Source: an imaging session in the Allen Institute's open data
# Near the border of layers 4 and 5: large cells that follow a film more faithfully, and cells that wake in the dark

About four tenths of a millimetre below the surface of a mouse's primary visual cortex, a crowd of small neurons gives way to larger ones. The slab of tissue described here lies across that change, so both kinds of cell could be watched at the same time, under the same stimuli and in the same state of alertness. The large cells followed a natural film more consistently than the small ones, although about half of their apparent lead came from where they lay and how clearly they could be seen. They were no better at signalling the stripes and spots with which visual cortex is usually tested.

A second surprise came after the experiment proper had ended. The screen apparently went dark while the microscope kept running, and about one cell in eleven became more active than it had been in any minute of the preceding hour.

## The circuit and the experiment

In the textbook account, layer 4 is the main entrance to visual cortex. Its small excitatory cells receive signals from the eye by way of the thalamus. Layer 5, directly beneath, is a main exit. Its pyramidal cells collect input from several layers and send the result to other cortical areas and to deeper parts of the brain.

The mouse was an adult female whose excitatory neurons made GCaMP6s, a protein that brightens when a cell fires. A two-photon microscope imaged six planes, 338 to 418 µm deep, six times a second for 61 minutes. Many cells appeared in more than one plane, and the 700 outlines amounted to about 438 distinct neurons. A "transient" below is an abrupt brightening well clear of the noise. At this depth it probably marks a burst of spikes, with most single spikes unseen.

The mouse had no task. She was head-fixed and free to run, which she did 17% of the time. She saw drifting stripes (gratings) that filled the screen or a 30° patch, flashed bright and dark spots, photographs changing three times a second, five minutes of plain grey, and a 30-second film shown 30 times. A cell is called selective if its responses depended on the stimulus more than in 99% of shuffled comparisons. All measurements come from this one session. Work by others is named as such, and none of the proposed mechanisms was tested here.

## The cells change within a few tens of micrometres

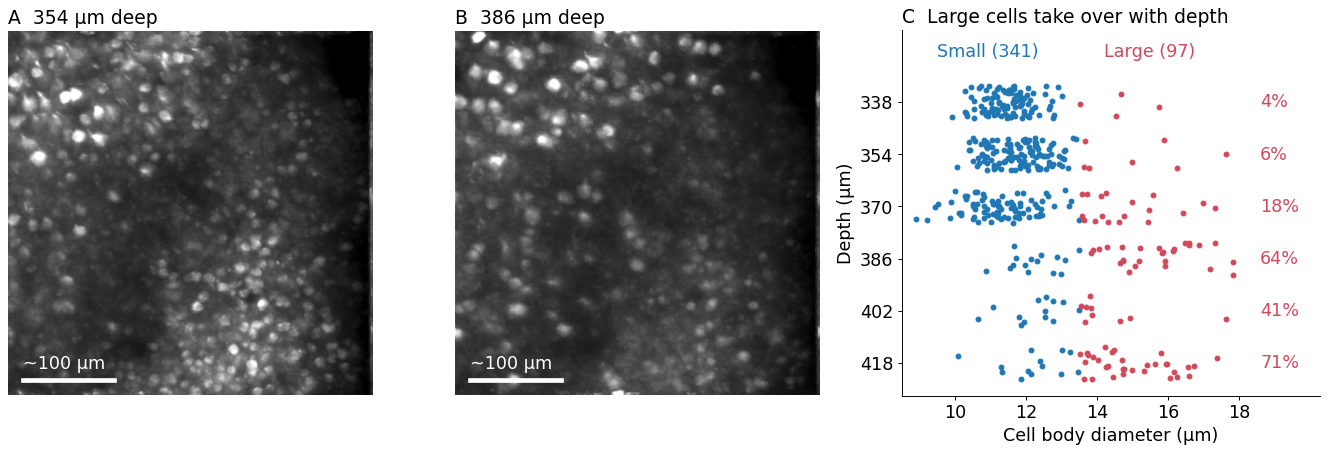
Taking the field to be 400 µm wide, the typical small cell was about 12 µm across and the typical large cell about 15 µm. With the dividing line at 13.5 µm, there were 341 small cells and 97 large ones. Large cells made up 9% of the upper three planes and 62% of the lower three, with the steepest change between 370 and 386 µm. The boundary ran about 10° off the imaging plane, so large cells appeared first in one corner and spread across the field with depth.

This is what the passage from layer 4 into upper layer 5 should look like, but no molecular marker confirms it. Sizes form a continuum, bright cells tend to look larger, and small cells are easily missed in the dim lower planes. "Small" and "large" therefore mean probably layer 4 and probably layer 5.

The large cells were the busier group. They produced a median of 0.67 transients a minute, against 0.29 for the small cells, although part of that gap reflects their cleaner signals. Transients fell to half their height in about 1.2 seconds in both groups, so the differences that follow are unlikely to come from slower clearance of calcium.

## Large cells follow natural scenes more consistently

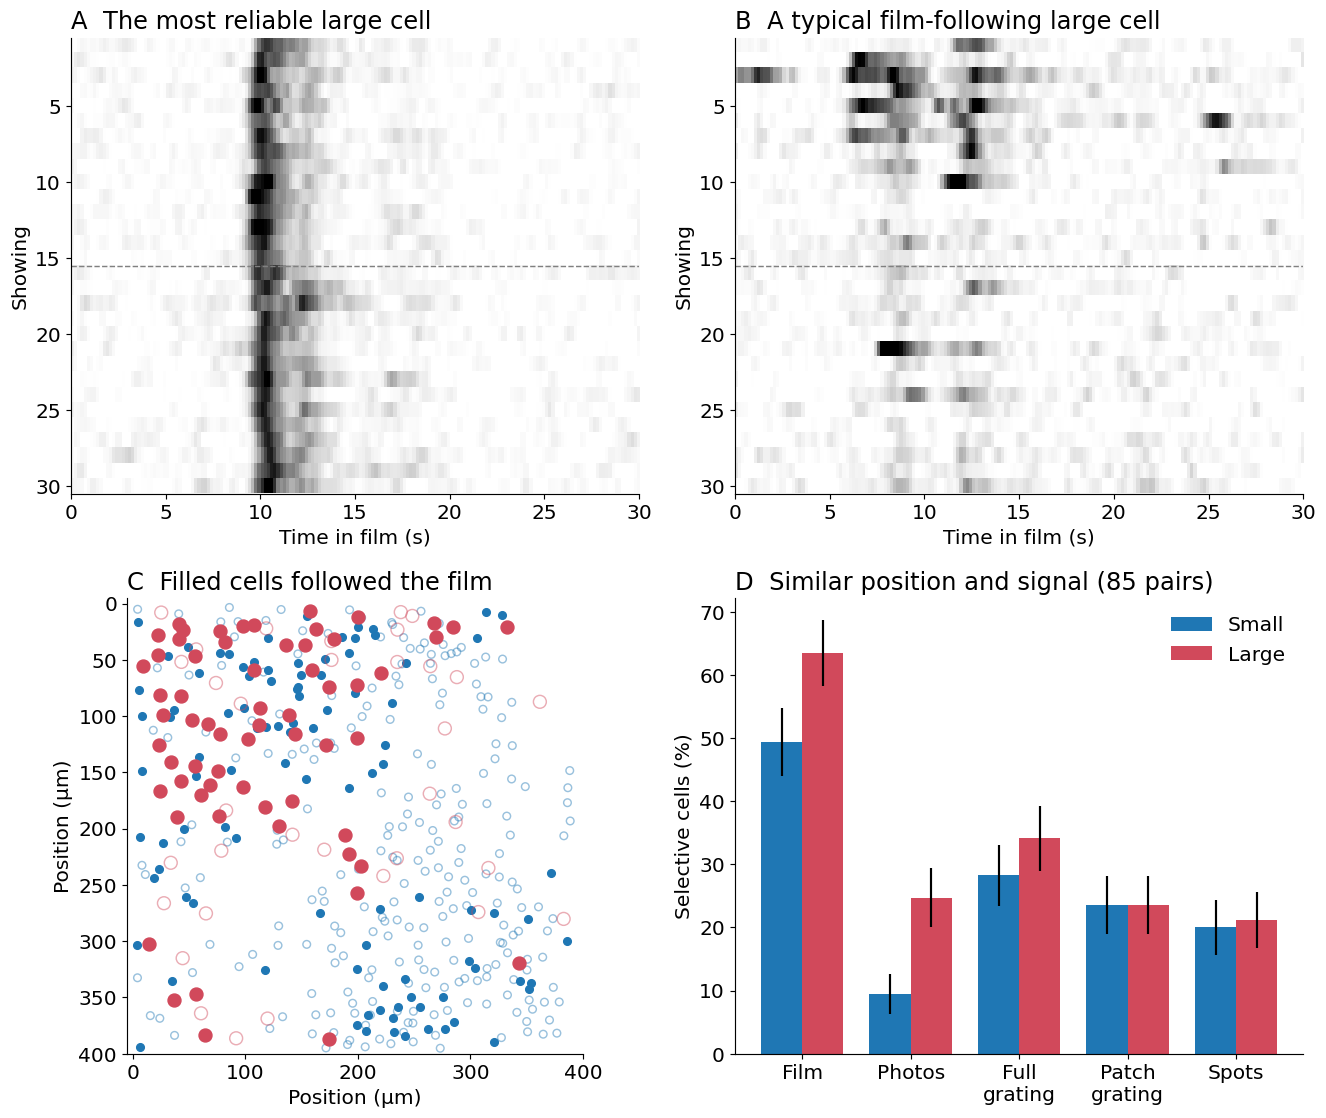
Of the large cells, 68% brightened sharply at consistent moments of the film, which is what "following" it means here. Of the small cells, 28% did. The difference is one of degree, since counting slower, fainter swings raises the shares to 80% and 63%. The 97 large cells together identified which second of the film was playing on 55% of occasions, in showings held out for the test, where guessing would give 3%. An equal number of small cells managed 21%, and all 341 reached 46%. The large cells also led in the seven showings during which the mouse stayed still (28% against 5% followed the film, both lower because there were fewer repeats).

Place mattered as well as size (panel C). In the corner where large cells were concentrated, 58% of small cells followed the film, against 19% elsewhere. That corner watched a different part of the scene, and its small cells lay nearer the boundary. Large cells are also easier to see. Among 85 pairs of large and small cells with similar position and signal quality, the shares narrowed to 64% and 49%, a gap on the edge of chance. Yet the large cells in these pairs repeated themselves clearly better. Their response profiles correlated at a median of 0.55 between halves of the showings, against 0.31, and they identified the second of the film twice as often (47% against 24%). Consistency also rose with depth, a measure that does not depend on judging cell size.

The advantage appeared only with natural scenes (panel D, with standard errors). In the matched pairs, 25% of large and 9% of small cells distinguished among the photographs. For full-screen gratings the shares were similar, 34% and 28%, and for grating patches both were 24%. For flashed spots, which reveal the small region of the screen that a cell watches, they were 21% and 20%. A test with stripes and spots alone would have missed the difference.

Layer 5 pyramidal cells in mouse visual cortex are known to fire bursts when input near the cell body coincides with input to their distant upper branches (Shai and colleagues, 2015, PLoS Computational Biology). A plausible guess is that natural scenes, with their many simultaneous features, supply such coincidences more often than a grating does. Because calcium imaging favours bursts, the small cells may also carry film information in single spikes that went undetected.

## Cells keep their moment but seldom answer it strongly

The cell in panel A above answered the same instant of the film on essentially every showing. It was an exception. Only three large cells responded clearly on more than 80% of showings. The typical film-following large cell, like the one in panel B, responded clearly at its best moment on one showing in four, with a faint response remaining on average in the others. Its six strongest showings supplied half of its total response. The typical film-following small cell responded clearly on about one showing in eight. In an average second of the film, fewer than 1% of all cells began a transient. During five minutes of grey, 64% produced none.

This unreliability was not a drift in what the cells preferred. The film came in two blocks that began 29 minutes apart, divided by the dashed line in the figure. A large cell's response profile correlated about as well between the blocks (median 0.57) as between alternate showings (0.61). With the mouse still, its best response was about a 10% rise in fluorescence in both blocks.

The cells also varied largely independently. Their fluctuations from showing to showing had a mean correlation of about 0.01 for neighbours 20–40 µm apart, and roughly half that beyond 320 µm. Imaging noise dilutes these values, while stray light from the surrounding mesh of fibres, the neuropil, inflates them. Close neighbours were scarcely more likely than distant cells to favour the same moments. Grating-selective cells within 50 µm of each other differed in preferred orientation by 43–45°, where chance gives 45°.

The likely picture is that stable connections decide when a cell can fire, while fluctuating input, including changes of gaze and eyelid opening, decides whether it reaches a burst on a given occasion. Because neighbours vary so independently, a target that listens to a hundred of them would receive a far steadier account than any one provides.

## A minority of cells wakes in the dark

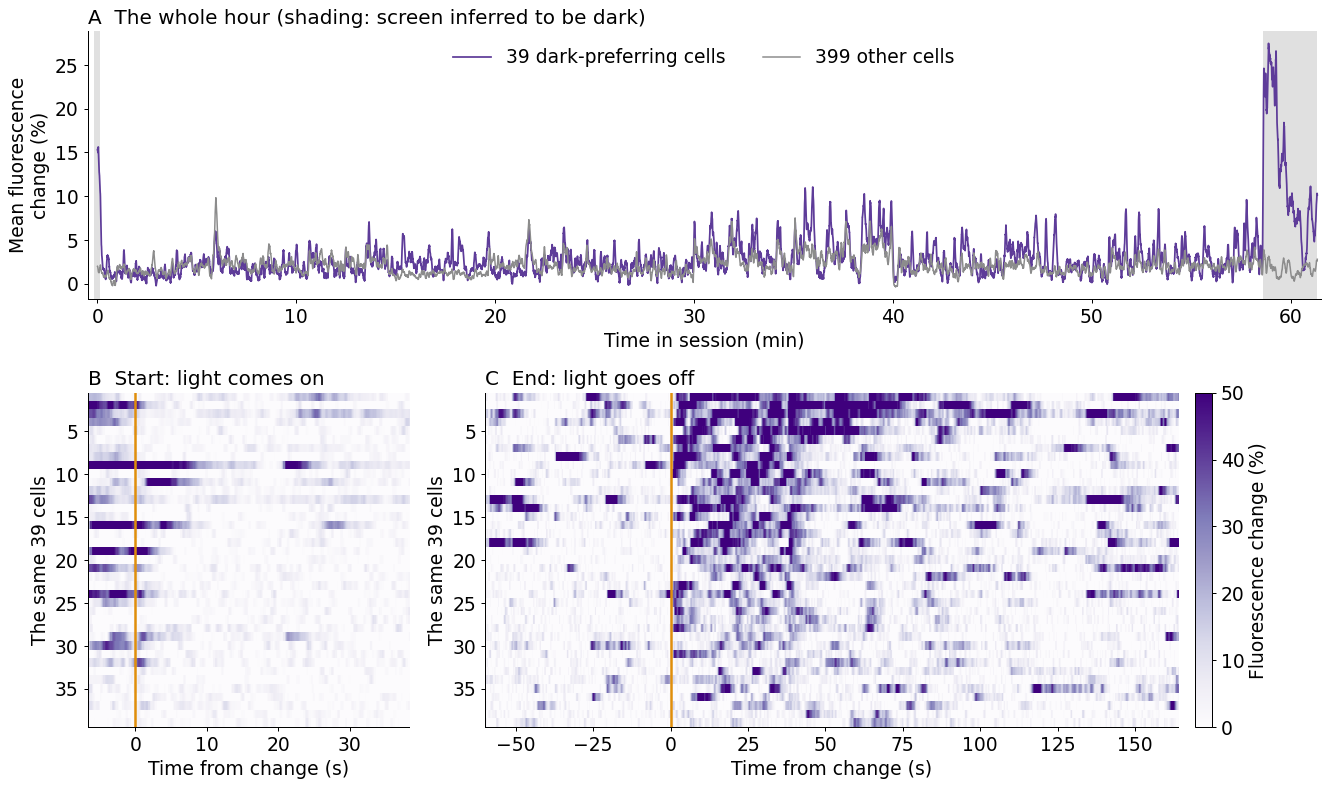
Eight seconds after the last film ended, the neuropil brightened by about 20% within a second. The pupil, glimpsed for half a second, opened to five times its usual area, after which it could no longer be tracked. The reverse had happened seven seconds into the recording, when an equally wide pupil rapidly constricted. Screen brightness was not recorded at these times, but the simplest reading is that the session began and ended in darkness.

For 39 cells, 9% of the total, the first minute of the final darkness was the most active minute of the session. A typical minute was the best for only five cells, and only one, during the photographs, was the best for as many. These 39 cells went from 0.5 transients a minute in the light to about 5, while the remaining cells hardly changed (0.46 to 0.41). Their mean fluorescence stayed 22–24% above baseline for 40 seconds and then declined. In the last minute of the recording it averaged 6%, still above their average of 2.6% in the light.

Cells picked for being active in one minute will naturally look active in that minute. The opening seconds of the session offer an independent test. There, almost an hour earlier, the same group averaged 14% above baseline while the other cells averaged 1.4%. That exceeded the group's activity in every one of 559 equally long stretches in the light, and it faded within about ten seconds of the light coming on. About a third of the group carried this early activity. Its presence at both ends of the session argues against slow drift of the tissue or damage from the laser.

Ordinary arousal is also a poor explanation. In the light, these cells reached only 3% above baseline when the mouse ran or her pupil was at its widest. A featureless screen was not enough either, since plain grey left them at about 2%. However, running was not recorded in the dark, and a startle at the start of scanning and at the loss of light cannot be excluded.

The group included 11 large and 28 small cells, scattered with no clustering. They were not blind to patterns, as 22 of them followed the film. One might expect them to be cells that like dark spots, but the few whose spot responses could be mapped mostly preferred bright ones, as did nearly two thirds of all mapped cells. One guess is that steady light holds these cells under inhibition, which darkness removes. Another is that they inherit a prolonged response to dimming from the retina. Either way, a grey screen and a newly dark one seem to put this circuit into different states, so "spontaneous activity" may depend on which is used.

## Running multiplies visual activity

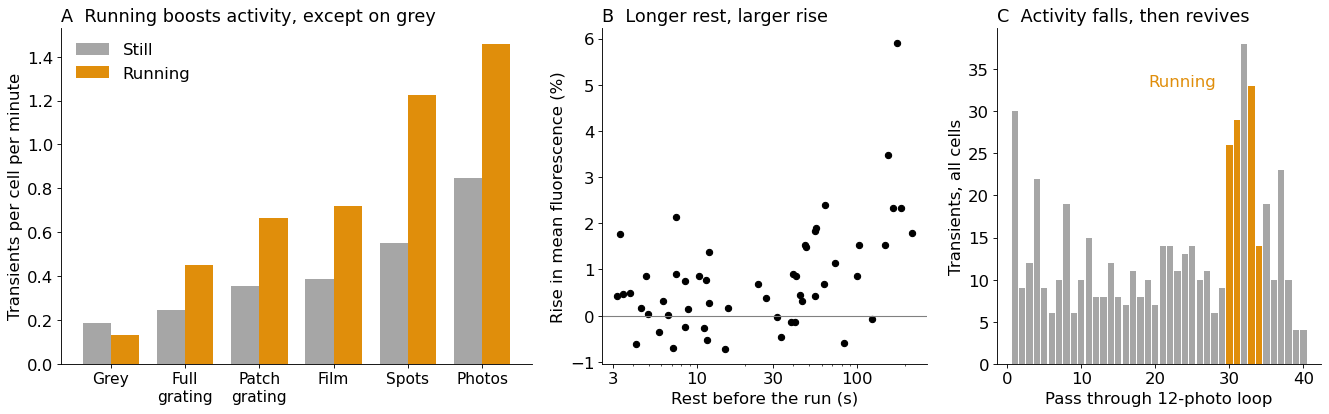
Running raised the rate of transients 1.7- to 2.2-fold during gratings, film, spots and the main set of photographs. On the grey screen it produced no increase: the rate was 0.19 a minute at rest and 0.13 when running. That comparison rests on just three bouts. Still, they included fast running, which argues against movement of the brain as the source of the extra transients. Running, or the arousal that accompanies it, seems to amplify visual drive in these cells and to supply little drive of its own. Others have similarly found excitatory cells largely unresponsive to running in darkness (Pakan and colleagues, 2016, eLife).

During the film, the large cells gained more. At the same moments of the film, running raised their transient rate 2.2-fold, against 1.5-fold in small cells, and the gap persisted at equal signal quality. A film-following large cell's chance of answering its best moment rose from 25% to 41%. Some of the variability described above therefore reflects the animal's state. Large cells also gained more during full-screen gratings (2.0-fold against 1.4-fold). During spots, photographs and grating patches, transients rose by similar factors in both groups.

Faster runs did not bring a larger boost. Runs after a long rest tended to raise mean fluorescence more, but this is only a hint. The rank correlation was typically about 0.3, depending on what counted as a run, and the 53 bouts in panel B show it at its strongest (0.45). For transients it was only about 0.2. Closely spaced runs also clustered in a few stimulus blocks, and within blocks the trend was not dependable.

Noradrenaline-releasing fibres in cortex are known to be most active around the start of walking and then to decline, whereas acetylcholine-releasing fibres stay active throughout (Reimer and colleagues, 2016, Nature Communications). Either signal could supply the boost, and neither was measured here.

## The surge at a new stimulus fades within seconds

A stimulus arriving after a grey pause drew a brief surge. In the first four seconds of the ten stimulus blocks, large cells typically produced about three times as many transients as they did at rest later in that block. The surge also appeared in the four blocks that began with the mouse still.

The clearest case was a loop of 12 photographs, repeated 40 times at just under four seconds a pass (panel C above). The population produced 30 transients on the first pass and 9 on the second. It then averaged 11 for nearly two minutes, with no further decline. On the thirtieth pass the mouse began a slow, halting walk, and four successive passes drew 26 to 38 transients, as many as when the loop was new.

This happened once, and it may be the usual boost from running rather than an undoing of adaptation. It does show that the quietened population was not exhausted. Part of the first surge probably reflects synapses that have rested during the preceding grey and then weaken with use. Part may be a moment of alertness at the change of scene. Together with the stable film responses, this suggests that responsiveness here is set mainly by the last few seconds and by the animal's state, with little wear over half an hour.

## A layer difference that was really a map

About a fifth of the cells were selective among full-screen gratings (21%), and a similar share among grating patches (23%). These are probably underestimates, given the dim signals and eight repeats of each grating. Only 39 cells were selective for both, against 53 for the full screen alone and 61 for the patch alone.

At first sight the layers seemed to divide this work. Among cells selective for just one size, small cells favoured the patch by 55 to 32, and large cells favoured the full screen by 21 to 6. But the cortex holds a map of visual space, and here it shifted by about 5° for every 100 µm. The patch lay off-centre, closest to the view of the side of the field where large cells were scarce. In that third of the field, 41% of cells were selective among patches, against 9% in the opposite third. Selectivity for full-screen gratings was similar on both sides, 22% and 23%. Once position was taken into account, neither cell size nor depth predicted selectivity for the patch.

On the side that the patch covered best, enlarging a cell's preferred grating to fill the screen, in separate blocks, cut the response to 38% of its value. This is surround suppression, which in the upper layers is known to involve somatostatin-containing inhibitory neurons that pool activity over a wide area (Adesnik and colleagues, 2012, Nature). Similar inhibition may act here, or the suppression may arrive with the input from the thalamus. Whether it weakens on passing from layer 4 into layer 5 is a question that this placement of the patch leaves open.

